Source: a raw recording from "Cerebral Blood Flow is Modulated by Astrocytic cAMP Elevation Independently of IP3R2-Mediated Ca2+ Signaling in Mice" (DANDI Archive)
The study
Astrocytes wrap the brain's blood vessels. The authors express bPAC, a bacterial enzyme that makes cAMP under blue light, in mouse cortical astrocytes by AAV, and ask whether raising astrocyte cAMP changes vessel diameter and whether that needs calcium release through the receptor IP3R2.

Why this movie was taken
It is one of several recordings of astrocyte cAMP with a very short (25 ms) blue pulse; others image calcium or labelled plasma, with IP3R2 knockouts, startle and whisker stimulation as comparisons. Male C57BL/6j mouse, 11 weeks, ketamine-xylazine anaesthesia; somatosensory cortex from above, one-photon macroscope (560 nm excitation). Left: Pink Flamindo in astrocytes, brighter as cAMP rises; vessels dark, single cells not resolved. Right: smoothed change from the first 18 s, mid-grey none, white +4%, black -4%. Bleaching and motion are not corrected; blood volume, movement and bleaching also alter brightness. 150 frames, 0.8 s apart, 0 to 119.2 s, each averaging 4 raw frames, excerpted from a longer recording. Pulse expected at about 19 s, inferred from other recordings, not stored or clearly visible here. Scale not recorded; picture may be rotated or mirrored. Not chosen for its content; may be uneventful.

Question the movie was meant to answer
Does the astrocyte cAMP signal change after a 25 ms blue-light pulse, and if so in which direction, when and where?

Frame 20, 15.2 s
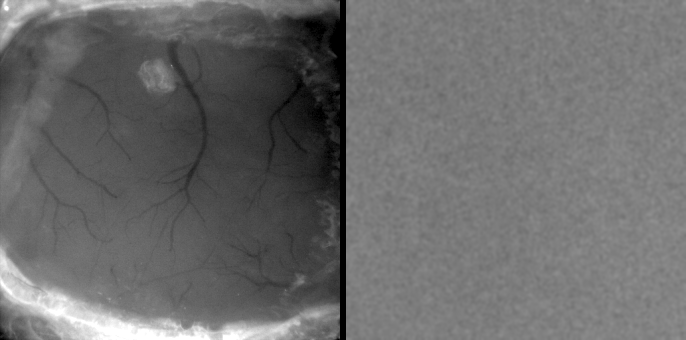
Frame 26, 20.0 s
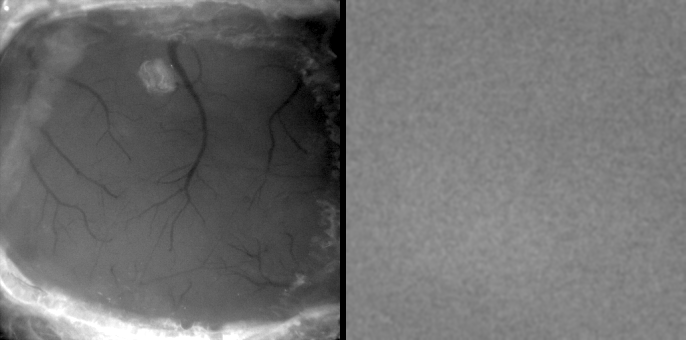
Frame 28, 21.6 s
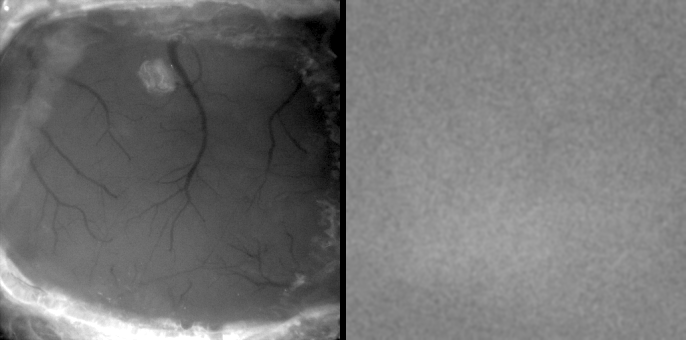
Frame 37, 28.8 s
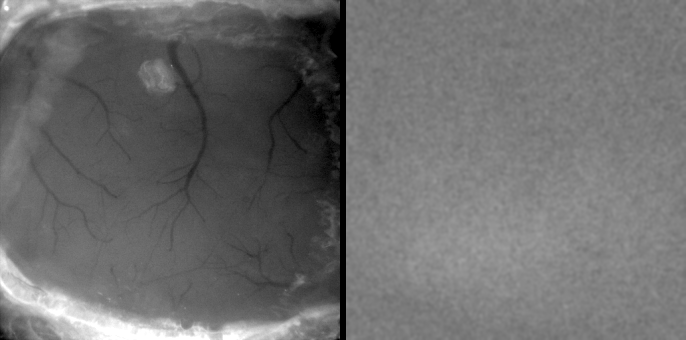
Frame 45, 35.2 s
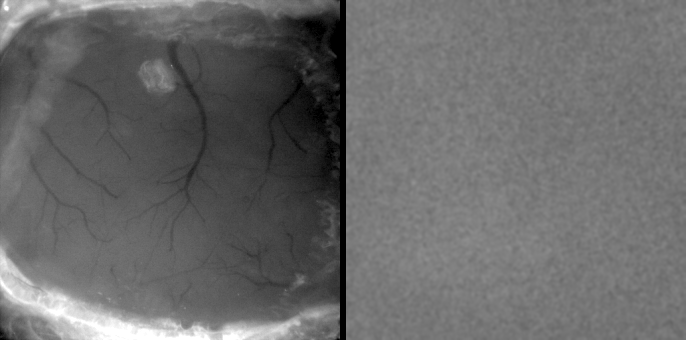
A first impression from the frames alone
A single regional Pink Flamindo rise at the expected pulse time, growing in parallel and fading over about 20 s. Frames: the change map brightens from 19.2 s, is clearest at 21.6 to 30.4 s, and loses its shape by about 43 s. By the notes' measurements its lead over the least-changing cortex peaks near 1.2%, several times the earlier regional fluctuations, and no later event repeats it. Established: bPAC stays active for seconds after blue light, and Pink Flamindo brightens with cAMP. Inference: many astrocytes probably made cAMP together and then hydrolysed it after one very short flash. Similar brightening at the same moment in other recordings supports a timed cause. A light-evoked fall in capillary blood volume is not excluded.

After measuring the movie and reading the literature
Short blue flash briefly raises astrocyte cAMP signal
In 5 of 5 recordings opened, a patch of mouse cortex whose astrocytes carry a light-driven cAMP enzyme glowed about 1 to 2% brighter in the cAMP sensor at the expected moment of a 25-thousandths-of-a-second blue flash, as the experiment was built to do, although no recording without the enzyme or without the flash was available for comparison.

No recording without bPAC, without the flash, or corrected for haemoglobin was available, so what follows is a well-timed signal with an inferred cause.

The flash lasts 25 ms; the response lasts twenty seconds. In this mouse, with bPAC and the cAMP sensor Pink Flamindo in cortical astrocytes, a broad patch of cortex starts to brighten at 18.8 s, climbs for about four seconds to some 1% above its surroundings, and is nearly gone by 40-43 s. The step recurs in 5 of 5 movies opened, from probably three animals, and no later window in any of them matches it, even when the spatial template comes from another animal. The raw-contrast panel shows the same course, without temporal smoothing and with shifts of at most 0.01 px in the main movie, so averaging, excerpting or display did not make it. The weakest case is movie 68, where it is a step on a steep decline with a less similar map.

One description needs changing: the patch is not tied to the branches of the large vessel. It lies at nearly the same camera position under a different vessel pattern. I infer that it marks the blue beam or a standard injection site. Out to 130 px the tissue brightens together; no travelling front is seen at this sampling.

The best explanation is the intended one: bPAC made cAMP. Brief flashes on bPAC drive cAMP-gated currents for tens of seconds in cells, and Pink Flamindo reported bPAC-made cAMP in HeLa cells, with little effect of blue light on the sensor alone. That the fall reflects hydrolysis is untested.

Two rivals remain open. Pink Flamindo is built on mApple, whose relatives brighten under blue light without ligand, but the measured in vivo case peaks near 0.12 s and is gone within a second; here the frame at 19.2 s holds only 19-32% of the peak. A fall in blood volume could also mimic a rise. In 4 of 5 movies vessels brightened less than adjacent tissue, beyond any later window, which speaks against it; movie 68 is neutral, and a capillary-only fall is not excluded. Blue light is known to widen vessels, which would dim the picture.

The source paper was not in the open collection, but the record's title and session name show that this measurement was the purpose. The finding is a sound positive result of known kind rather than a discovery. What is left is quantitative: half-decay 12-16 s after the flash in the 4 movies that can be timed, against a 33 s constant in a cell line, in conditions too different to compare closely.

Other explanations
1. Light-evoked fall in blood volume (less 560 nm absorption): about 0.07 as main cause. For: 1-2% is within haemodynamic range, and movie 68 gives no evidence against it (vessel/flank step +0.16%, inside its later range -0.07 to +0.23). Against: in 4 of 5 movies vessels brightened LESS than the tissue beside them, vessel/flank step -0.23, -0.14, -0.16 and -0.28% in 63, 62, 60, 61, each below every later window; a loss of blood should show at least as strongly at vessels. Caveats: unlabelled vessels dilute a tissue signal anyway, so the test does not exclude a capillary-only fall. Blue light dilates arteries in naive mice and an LED widened arterioles in control mice too, which predicts dimming.
2. Direct blue-light photoactivation of the sensor: about 0.05. For: Pink Flamindo is built on mApple and mApple sensors do this in vivo; it would also give a beam-shaped, flash-locked patch. Against: RdLight1 photoactivation peaks at 115-129 ms with tau 0.4-0.5 s, whereas the signal here keeps climbing for 4-7 s; little sensor-only response in HeLa cells. Constructs differ and Pink Flamindo was not tested in vivo; it could contribute to the first frame.
3. Spontaneous event, arousal or noradrenaline: 0.02. Against: same time in 5 of 5, anaesthesia; in vivo Pink Flamindo needed noradrenergic stimulation longer than 10 s.
4. Motion, lamp, averaging or display: below 0.01.

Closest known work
Nearest opened: PMC5544736 (at passages): Pink Flamindo plus bPAC with blue light in HeLa cells, rapid rise with amplitude and duration set by light duration, sensor-only control nearly flat; also in vivo astrocyte cAMP imaging by two-photon. Same sensor and enzyme. Left over here: the combination in living cortical astrocytes with one 25 ms flash, and its time course, which the unread source paper probably reports.
PMC6218482 (opened at passages): 10 ms pulse on bPAC gives cAMP-gated currents for tens of seconds. Same enzyme and pulse scale; different cells and readout.
PMC8522238 (opened at passages): 50 ms flashes on bPAC and PACmn in neurons give reversible cAMP currents.
PMC6981284 (opened at passages): Pink Flamindo in cortical astrocytes in vivo, driven by noradrenergic axons; two-photon.
PMC10487464 (opened at passages): similar macroscope, thinned skull and blue LED with Opto-Gq; arterioles widened in controls too.
PMC5290324 and PMC11095934, opened at passages: photodilation and mApple photoactivation artefacts.
PMC4468581 (opened at passages): ChR2 in astrocytes, blood-flow rise spreading from the spot; no cAMP measured.
PMC12554215 (search listing only; not opened): red-light PAC in cortical astrocytes.

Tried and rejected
Measurements against or not supporting my reading: movie 68 first looked negative, shows only a step on a steep decline after detrending, has a less similar map (r 0.54-0.74) and its vessel test does not argue against blood loss. The control patch near the vessel in 63 rose almost as much as its surround (0.26 v 0.33%), so it is a weak control. The least-changing cortex also rises about 0.2-0.5% in some movies (plots), so the subtraction hides a small wide component. Rise and decay constants are not separable in 61 and 62. In 62 the difference keeps drifting below baseline later.
Spread from the centre: ring onsets agree within about 0.2 s out to 130 px in the main movie, no wave seen at 0.8 s sampling. Link to the vessel's terminal branches: not supported, since the patch keeps its frame position under a different vessel pattern. Circular template: replaced with one from another animal, result stands. Plasma knockout movie: bright walls by eye also before the pulse, so not used. The first reader's 1.2% lead matches the fixed-region step of 1.16% but exceeds my 0.98-1.05% peak; it depends on the regions chosen.

